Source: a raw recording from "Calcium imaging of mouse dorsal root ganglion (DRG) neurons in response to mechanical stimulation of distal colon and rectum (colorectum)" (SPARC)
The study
The authors image whole DRGs (T12 to S1), ex vivo and still connected to the colorectum, to find which sensory neurons respond to mechanical and chemical stimulation of the gut and where they lie.

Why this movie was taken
It is one of many recordings, across mice, ganglia and stimuli, made to survey colorectal afferents. This is the L5 DRG of a 16-week female, zymosan group. VGLUT2 neurons express GCaMP6f (brighter when calcium rises); only a small share serve the colon. The stimulus, read from the file name, is fluid flow along the colorectal lining (mucosal shear; 20-30 ml/min in the record); onset is not recorded. "Lyr1" may mean a focal layer (unsure). Top: widefield fluorescence, reduced in size. Bottom: same field, aligned, showing each spot's rise over baseline relative to its surroundings (black none, white 4%), lightly smoothed. It hides field-wide changes; focus shifts, movement or debris can light it up, and rings or crescents are probably dust. 175 frames, one in 12 of 2100, over about 35 s (timed from this mouse's other recordings); brief events can be missed. Scale unknown.

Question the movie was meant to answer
Does calcium change in any neurons of this ganglion during the recording, and if so where and when?

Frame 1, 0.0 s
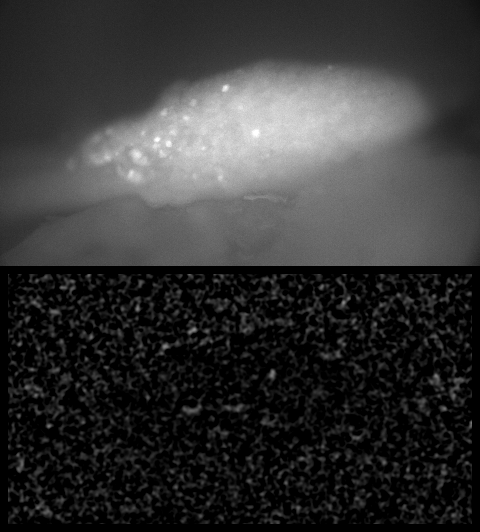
The L5 ganglion holds the cell bodies of sensory neurons whose axons split, one branch running to peripheral tissue and the other to the spinal cord. Spikes arriving from the periphery can invade the soma and open voltage-gated calcium channels, so GCaMP6f in these VGLUT2 neurons brightens within a fraction of a second and fades more slowly as calcium is cleared. The experiment asks whether flow along the colorectal lining excites any of them. In an earlier optical survey of L5 to S1 in the same kind of preparation, only 7 of 791 colorectal afferents lay in L5, and all 7 answered noxious distension and none shear (PMC6513768), so responders here should be few or absent. Zymosan in the colon makes mice hypersensitive to distension (PMC3477568), but this frame cannot show whether that happened.

At present the ganglion appears quiet. Bright round somata cluster at its tapered end, with a few scattered elsewhere, over a haze probably from deeper, out-of-focus neurons. Their steady brightness could reflect strong expression, high resting calcium or injury, so it is not evidence of firing. In the change map, faint crescents match no bright soma, so they are probably dust. One compact spot in the central haze stands out as well. It is near soma size but lies over no distinct cell body, and a single frame cannot show whether it is rising or falling. No neuron yet shows a convincing calcium rise.

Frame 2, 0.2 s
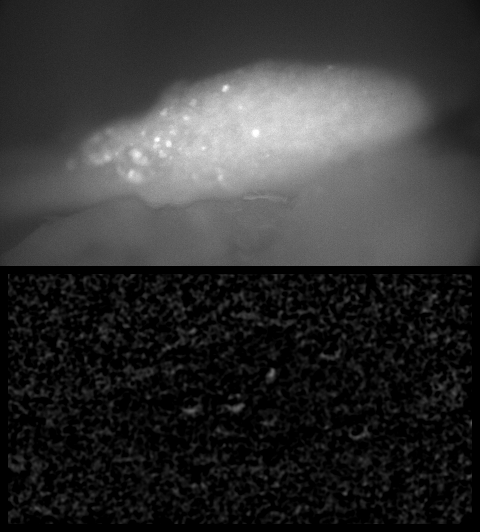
The ganglion stays quiet over these 0.2 s. GCaMP6f can rise within this time when a neuron fires a burst, but the bright somata at the tapered end and the isolated bright one in mid-ganglion hold their brightness, and none gains a matching spot in the change map. Either no spikes are reaching these cell bodies, or too few to lift somatic calcium above the noise. With flow onset unknown, this may simply be pre-stimulus rest.

The crescents are clearer now, but they open the same way and one lies beyond the ganglion's edge, where there should be no neuron cell bodies. That supports dust, displaced slightly as the tissue is realigned, over calcium. One compact spot in the central haze was already present at the start and sits over no distinct soma. A deep, out-of-focus neuron cannot be excluded, but without a clear rise and decay it does not count as a response.

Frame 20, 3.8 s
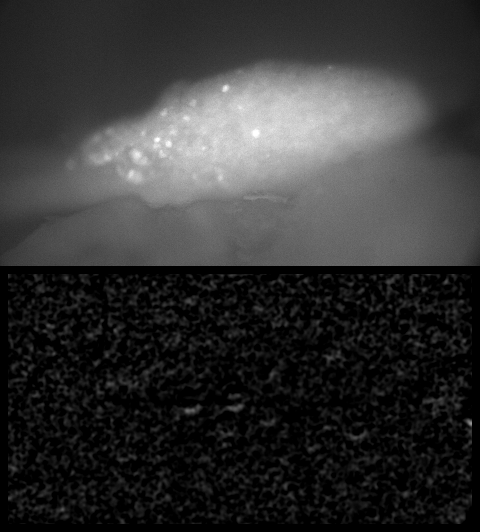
The ganglion still shows no new calcium rise. The clustered somata at the tapered end and the bright isolated neuron in mid-ganglion hold steady for 3.6 s, long enough for sustained firing in them to have built up a visible GCaMP6f signal. The tissue also lies still. Either shear has not begun, or it is not driving these cells detectably; brief single transients could still fall between sampled frames.

The one change is in the compact spot in the central haze, which starts about 2% above its surroundings and falls to roughly half its strength by 3.8 s, with a partial rebound near 2.2 s. A deep neuron clearing calcium after firing before the recording could fade at this pace. Against that, a patch of the haze right beside the spot is darker than usual by nearly as much, and calcium clearance in one cell would not darken its neighbour. A paired bright and dark patch points to a small local shift of tissue or a speck lying over it. Even if neuronal, the signal was strongest at the start, so it cannot be linked to a stimulus that began later. The two persistent crescents behave like fixed dust.

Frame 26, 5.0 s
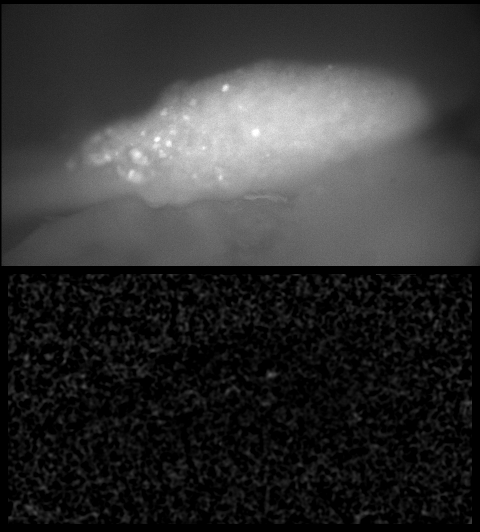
The ganglion is suddenly displaced at 5.0 s after lying still until 4.8 s, by about 1% of its length. It remains attached to the colorectum, so a pull or pressure change arriving from the gut is the likely cause, and flow probably starts here. In a distension recording of this same ganglion, the tissue shifts in graded steps and springs back after each one, so its position can report when the gut is loaded. No visible neuron answers yet: neither the clustered somata at the tapered end nor the isolated bright neuron in mid-ganglion gains a matching signal over these 1.2 s, though only the last frame could hold a response.

The two central crescents lose their lower arcs at the same moment, and faint upper arcs begin to show. A dust ring that stays put while tissue moves under it would switch rims in this way; neurons clearing calcium would not.

The compact spot in the central haze brightens again at 5.0 s, together with the displacement. Its dark neighbour is still there too. A small shift of tissue or of a speck over it therefore explains the spot better than renewed firing in a deep neuron.

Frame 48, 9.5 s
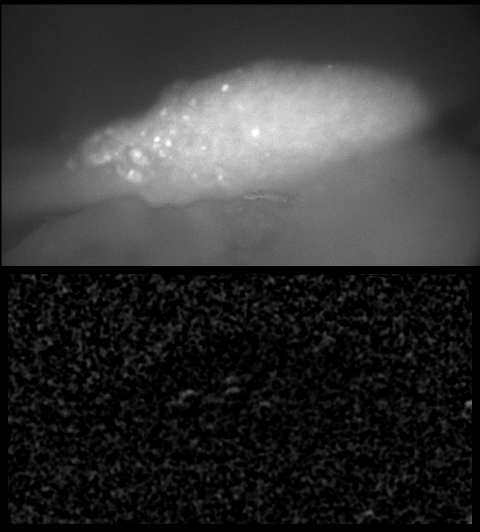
The ganglion stays displaced throughout these 4.5 s and jogs to and fro from one sampled frame to the next, as tissue tugged by pulsing flow or a pump might. Shear is therefore probably under way. Still, no visible soma gains a lasting calcium signal, neither in the cluster at the tapered end nor in the bright neuron in mid-ganglion. Repeated spiking there should have summed into a GCaMP6f rise spanning several of these frames. Small specks near the tapered end at 5.8 and 6.4 s each last one frame and look no different from noise. Silence during flow is what would be expected if few L5 cells serve the colon.

The paired central crescents are now upper arcs, opposite to those seen before the displacement, and they persist as long as the tissue stays displaced. This supports fixed dust rings with the ganglion shifted beneath them.

The compact spot in the central haze is nearly lost by 5.8 s, but it returns at about 7.4–8.4 s at roughly half its starting strength and then weakens. The dark patch beside it persists in step. A deep neuron firing weakly a second time is conceivable, but the paired darkening favours a local shift or a moving speck.

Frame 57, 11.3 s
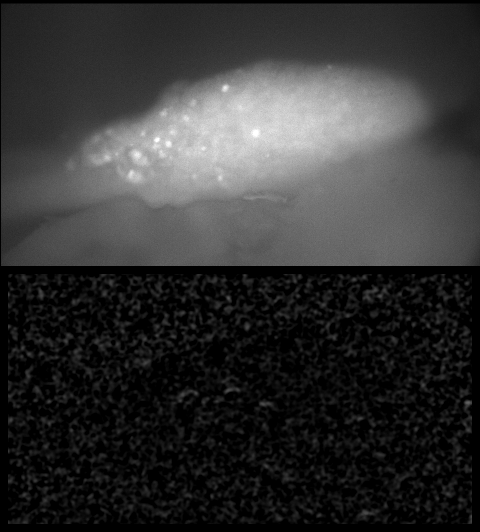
The ganglion stays quiet for another 1.8 s while it remains displaced and jogging, so flow has probably been running for about 6 s. Neither the clustered somata at the tapered end nor the bright mid-ganglion neuron gains a calcium signal that rises and then decays. In other work, shear-sensitive afferents made up nearly half of the colorectal afferents in L6 but none of the seven found in L5 (PMC6513768). A responder here would be an exception, and if it lay deep, the fluorescent haze would dilute its rise. The visible somata, however, show no sign of sustained firing. The compact spot in the central haze and its dark neighbour both fade almost completely by about 10.5 s. Loss of the two together fits a shifting speck or patch of tissue better than calcium clearance.

A faint, short streak beside the bright mid-ganglion neuron persists through the interval. It was already present at 9.5 s, is flattened rather than soma-shaped, and lies next to the cell body instead of over it. Dust explains it better than calcium entry into that neuron. The paired crescents sharpen by 10.9 s and weaken by 11.3 s without moving onto any soma, still consistent with dust.

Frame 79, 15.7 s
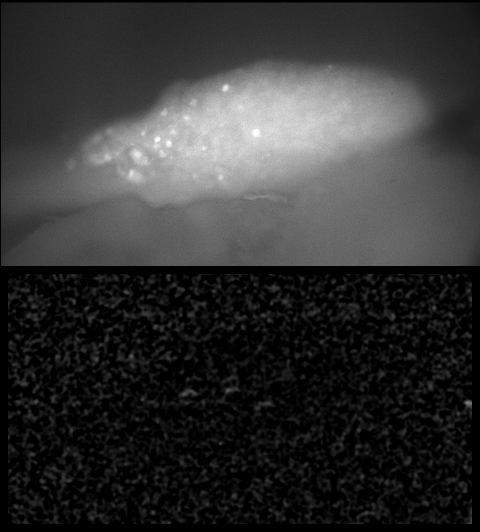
The ganglion remains quiet for another 4.4 s. The clustered somata at the tapered end and the bright mid-ganglion neuron show no calcium rise and decay, so any flow now under way is not producing detectable sustained firing in them. This silence cannot separate absent colonic input from input too weak to lift somatic calcium above the noise.

A faint, diffuse patch appears along the ganglion's sloping margin at 12.7 s and again at 14.9 s, but is gone by the next sampled frame each time. At 14.9 s the paired crescents strengthen with it, which fits slight tissue movement better than neurons firing together. The streak beside the mid-ganglion neuron persists without building, so it still looks like an artefact.

At 15.7 s a pinpoint speck lies over a small soma near the lower margin. It is smaller than the cell body and barely above noise, so it does not yet count as a response.

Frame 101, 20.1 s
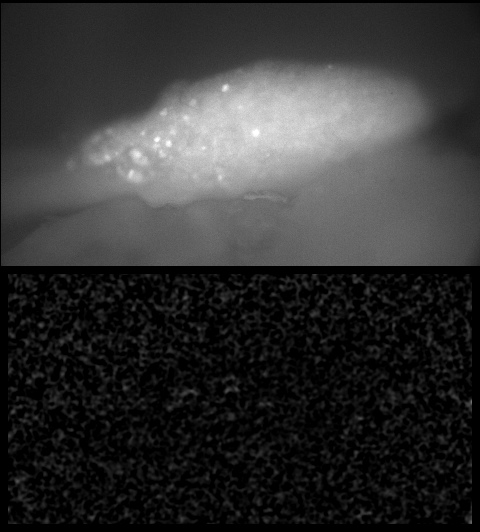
The ganglion remains quiet for another 4.4 s, although it is still displaced and jogging as it has been since 5.0 s. Neither the clustered somata at the tapered end nor the bright mid-ganglion neuron develops a calcium rise that builds across frames. If that movement marks flow, about 15 s of shear has not recruited detectable sustained firing in the visible L5 neurons.

The small soma near the lower margin shows its pinpoint speck again at about 16.9–17.3 s and once more near 18.3 s, but not at 17.9 s or clearly at 20.1 s. Recurrence at one cell makes random speckle a little less likely, and brief, weak bursts are conceivable. However, the cell's own fluorescence stays within about 1% of its usual level, close to its frame-to-frame noise. Each return also coincides with one of the larger excursions of the tissue, and a small bright cell is especially sensitive to slight misalignment, so it still does not count as a response.

The streak beside the mid-ganglion neuron is weaker near 19.5 s and still faint at 20.1 s without ever spreading over the soma. That remains unlike calcium entering and clearing from the cell.

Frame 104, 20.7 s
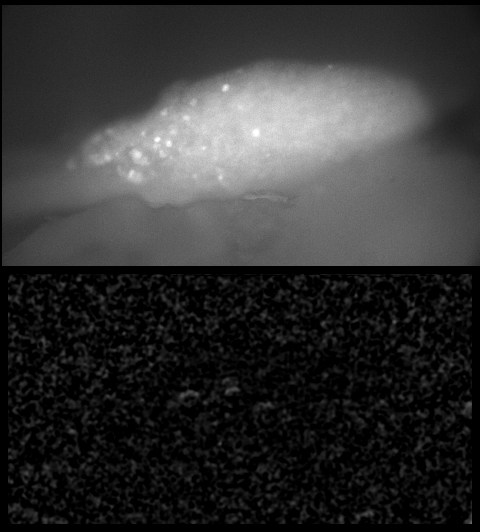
The ganglion remains quiet: over these 0.6 s the clustered somata at the tapered end and the bright mid-ganglion neuron show no calcium rise, so there is still no sign of shear-driven firing in them.

The small soma near the lower margin shows its pinpoint speck yet again, faint at 20.5 s and slightly clearer at 20.7 s. A burst of spikes could lift GCaMP6f this quickly, but calcium filling a cell body should brighten most of the soma, and this speck covers only part of it while the cell's overall fluorescence stays within noise. It also returns as the tissue makes one of its largest excursions and the streak beside the mid-ganglion neuron strengthens. That shared timing favours imperfect alignment of a small bright cell, although not every such excursion lights it. A weak transient is not excluded; a rise that spread across the soma and then decayed while the tissue held still would be more convincing.

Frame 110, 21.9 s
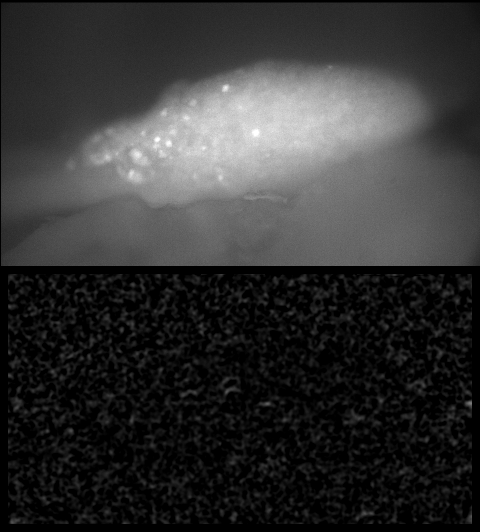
The ganglion stays quiet for another 1.2 s. Neither the clustered somata at the tapered end nor the bright mid-ganglion neuron shows a calcium rise across its cell body, so shear-driven firing is still not detectable in them.

The streak beside the mid-ganglion neuron sharpens by 21.1–21.3 s, dims at 21.5 s and partly recovers. Calcium entering that neuron should brighten the soma itself, but the streak stays narrow and off to its side. A spot at the edge of the field, well outside the ganglion where no sensory cell bodies lie, strengthens over the same frames. This shared timing makes a fixed artefact or alignment effect the better explanation.

The small soma near the lower margin has lost its speck by the end, without the signal ever spreading across the cell. A weak transient could have faded in this time, but with no clear rise or decay it remains unsupported as a response.

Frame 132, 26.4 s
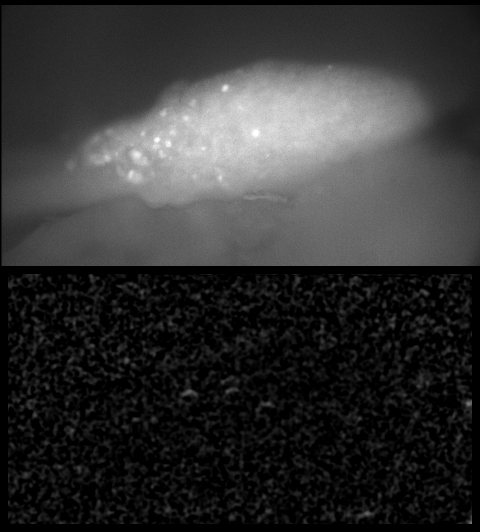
The ganglion remains quiet for another 4.5 s. Neither the clustered somata at the tapered end nor the bright mid-ganglion neuron gains a calcium signal that fills its cell body, and the small soma near the lower margin stays without its speck. Repeated bursts in these cells should have summed into a visible GCaMP6f rise over this time. If shear is under way, its input to L5 is absent, too weak, or confined to neurons hidden in the haze.

One of the paired crescents becomes more compact and brighter by 26.4 s, so it looks more like a cell body. However, no distinct soma lies directly beneath it. It is strongest at 23.3 and 26.4 s, when the field shifts and a spot well outside the ganglion also strengthens. Dust carried by realignment still explains it better than calcium entry; a deep neuron is possible but unsupported.

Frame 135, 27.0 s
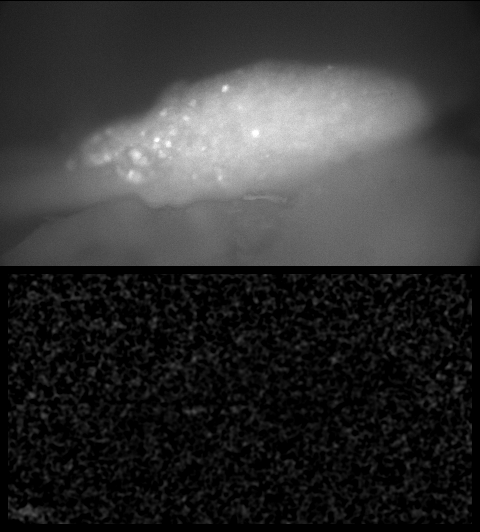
The ganglion returns almost to its original position between 26.6 and 27.0 s, ending about 22 s of displacement and jogging. If the gut was pulling on it during flow, flow has probably just stopped. The neurons do not mark the change: the clustered somata at the tapered end and the bright mid-ganglion neuron keep their brightness, and none gains a calcium rise filling its cell body as the load comes off.

The compact crescent that had begun to resemble a soma dims by 26.6 s and is mostly lost by 26.8 s, together with its partner, the streak beside the mid-ganglion neuron and the spot outside the ganglion. Separate neurons would be unlikely to clear calcium in step with a spot where no neuron lies, so this weakens the deep-neuron reading further and favours dust left behind as the tissue moves back. A faint smear near the crescent's site at 27.0 s is too weak to call a new rise.

A diffuse haze near the sloping margin at 26.6 s outlines no soma and fades, and the patch appearing at 27.0 s lies far outside the ganglion. Neither is evidence of firing, so a response to shear remains undetected.

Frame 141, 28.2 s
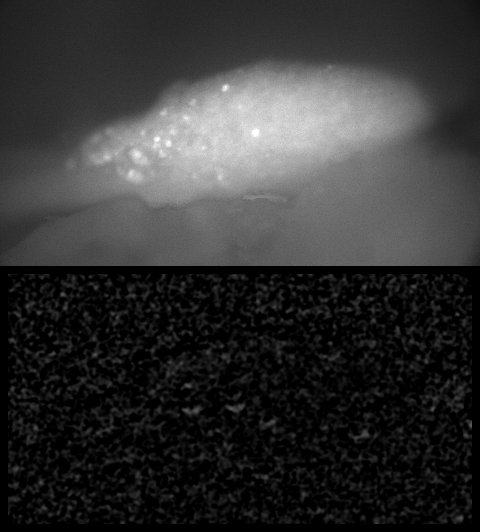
The ganglion remains quiet for another 1.2 s now that it lies still again. The clustered somata at the tapered end and the bright mid-ganglion neuron hold their brightness, and none gains a calcium rise filling its cell body. Flow has probably stopped, so there is no sign of firing outlasting it or set off by its end.

The smear at 27.0 s proves to be the start of the crescents' return: both are back by 27.2 s as lower arcs, the form they had before the displacement and opposite to the upper arcs seen during it. Fixed dust would do this when the tissue comes back; two neurons would not. A small flattened spot joins them by about 27.4 s, near a dim soma at the cluster's upper edge. It was also present, more weakly, before the displacement, is smaller than a typical soma here and arrives with the artefacts, so it too is probably dust.

The haze near the sloping margin now persists for about a second, longer than before. Deep neurons rising together could produce this, but it outlines no cell, so slight tissue tilt or refocusing is likelier.

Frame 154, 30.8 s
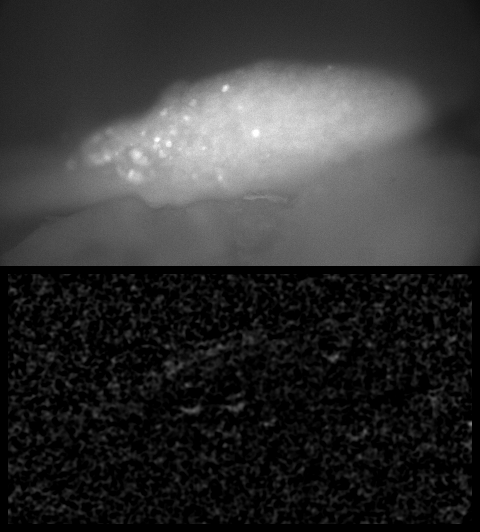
The ganglion's visible neurons remain quiet for another 2.6 s: neither the clustered somata at the tapered end nor the bright mid-ganglion neuron gains a calcium rise filling its cell body. With the tissue back at rest since about 27 s, this is probably the period after flow, so a late or lingering discharge is also undetected.

The haze at the sloping margin persists, with a brighter knot from about 29.4 s, and by 30.8 s it has drawn out into a narrow band following the ganglion's edge. Calcium in neurons should appear as round somata, so a band tracing the tissue outline strengthens the case for drift or tilt of the ganglion, which is still creeping slightly after its return. It could mask a weak responder there.

The small flattened spot keeps its place above one crescent, and by 30.4 s a fainter partner lies above the other. This matching arrangement suggests upper rims of dust rings, so firing is now less likely there.

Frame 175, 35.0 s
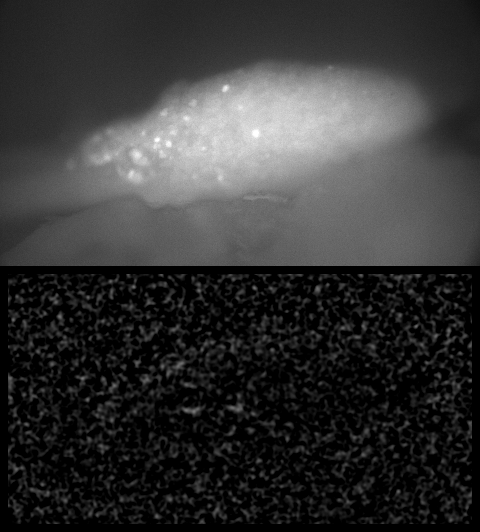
The ganglion ends the recording as it began, with no convincing calcium response. Over these last 4.2 s the clustered somata at the tapered end and the bright mid-ganglion neuron hold steady, and none gains a rise filling its cell body.

The band along the sloping margin persists and by 34.2 s reaches farther toward the tapered end, still tracing the tissue edge, so slow drift or tilt remains likelier than many neurons firing together. Its brighter knot stays in place, so a weak deep responder there cannot be excluded, but no soma-shaped rise and decay emerges. The band's apparent fading at 35.0 s coincides with stronger speckle everywhere, so it should not be read as calcium clearance. The crescents and their upper rims also persist, as dust would.

The displacement from 5.0 to about 27 s probably spanned the flow, so the visible somata were most likely silent before, during and after it. That fits earlier work in which L5 held under 1% of the colorectal afferents recorded from L5 to S1 and none of these responded to shear (PMC6513768). With deep cells veiled and flow timing inferred, it does not prove that shear-sensitive neurons are absent.

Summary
DRG neurons carry signals from peripheral tissue to the spinal cord. When spikes invade a soma, voltage-gated calcium channels open and GCaMP6f brightens quickly, then fades as calcium is cleared. Sustained firing should therefore fill a cell body with signal across several sampled frames.

No visible soma did this over 35 s. Fifteen bright somata, including the mid-ganglion neuron, rose by no more than 0.7% relative to their surroundings when averaged over a second. In an L6 ganglion during distension, the same measure finds rises of 5–16%.

The clearest physical event is movement. The ganglion lay still until 4.8 s, was displaced by about 1% of its length at 5.0 s, jogged until 26.8 s and was back at rest by about 27.4 s. Flow probably ran over that window. The paired crescents and the streak beside the mid-ganglion neuron are almost certainly dust rings, whose lit rims switched as the tissue moved: lower arcs before and after, upper arcs during the displacement. From about 26.6 s a band along the sloping margin probably reflected drift or tilt.

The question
No neuron shows a convincing calcium change at any time. The movie answers this fairly clearly for the in-focus somata, before, during and after the probable flow, but poorly for deep neurons.

The weakest exclusions are the central spot, the small lower-margin soma and the knot in the marginal band. The central spot was brightest at the start, about 2% above its surroundings, returned at 7.4–9.5 s and was gone by about 10.5 s. An equally lasting dark patch lay beside it, so a moving speck or local shift is likelier than a deep neuron, and it preceded the displacement. The lower-margin soma showed partial specks between 15.7 and 20.7 s while its whole fluorescence stayed within about 1%. The knot, clearest from 29.4 s, had no cell outline.

Brief transients could fall between sampled frames. A field-wide rise would be hidden in the change map, but the ganglion's own fluorescence rose only about 0.4% near 8–11 s, and its surroundings brightened proportionally more, which suggests stray light. The silence fits earlier recordings in which L5 held 7 of 791 colorectal afferents, none responsive to shear (PMC6513768). Effects of zymosan cannot be judged without controls.

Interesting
1. Ganglion position may record the stimulus. In a second shear recording of this ganglion the dust rims switch at about 5.6 and 27.4 s, a similar 22 s, and in a distension recording the tissue shifts in five growing steps. Displacement is certain; that flow caused it here is probable. Synchronized valve signals and colon video, with and without a smooth-muscle relaxant, would separate fluid pressure from gut contraction.

2. Sharply outlined bright somata concentrate at the tapered end. This could reflect focal depth, uneven GCaMP expression or local dissection injury. The pattern is clear, but focus is a strong alternative. Focal stacks, a viability dye and later VGLUT2 staining could separate these.

3. A few somata stay much brighter than others, including the mid-ganglion cell. They may express more sensor or hold high resting calcium, perhaps too close to saturation to report firing. Steadiness is well supported; the cause is unknown. Depolarization with potassium chloride would test responsiveness, and a ratiometric dye would measure resting calcium.

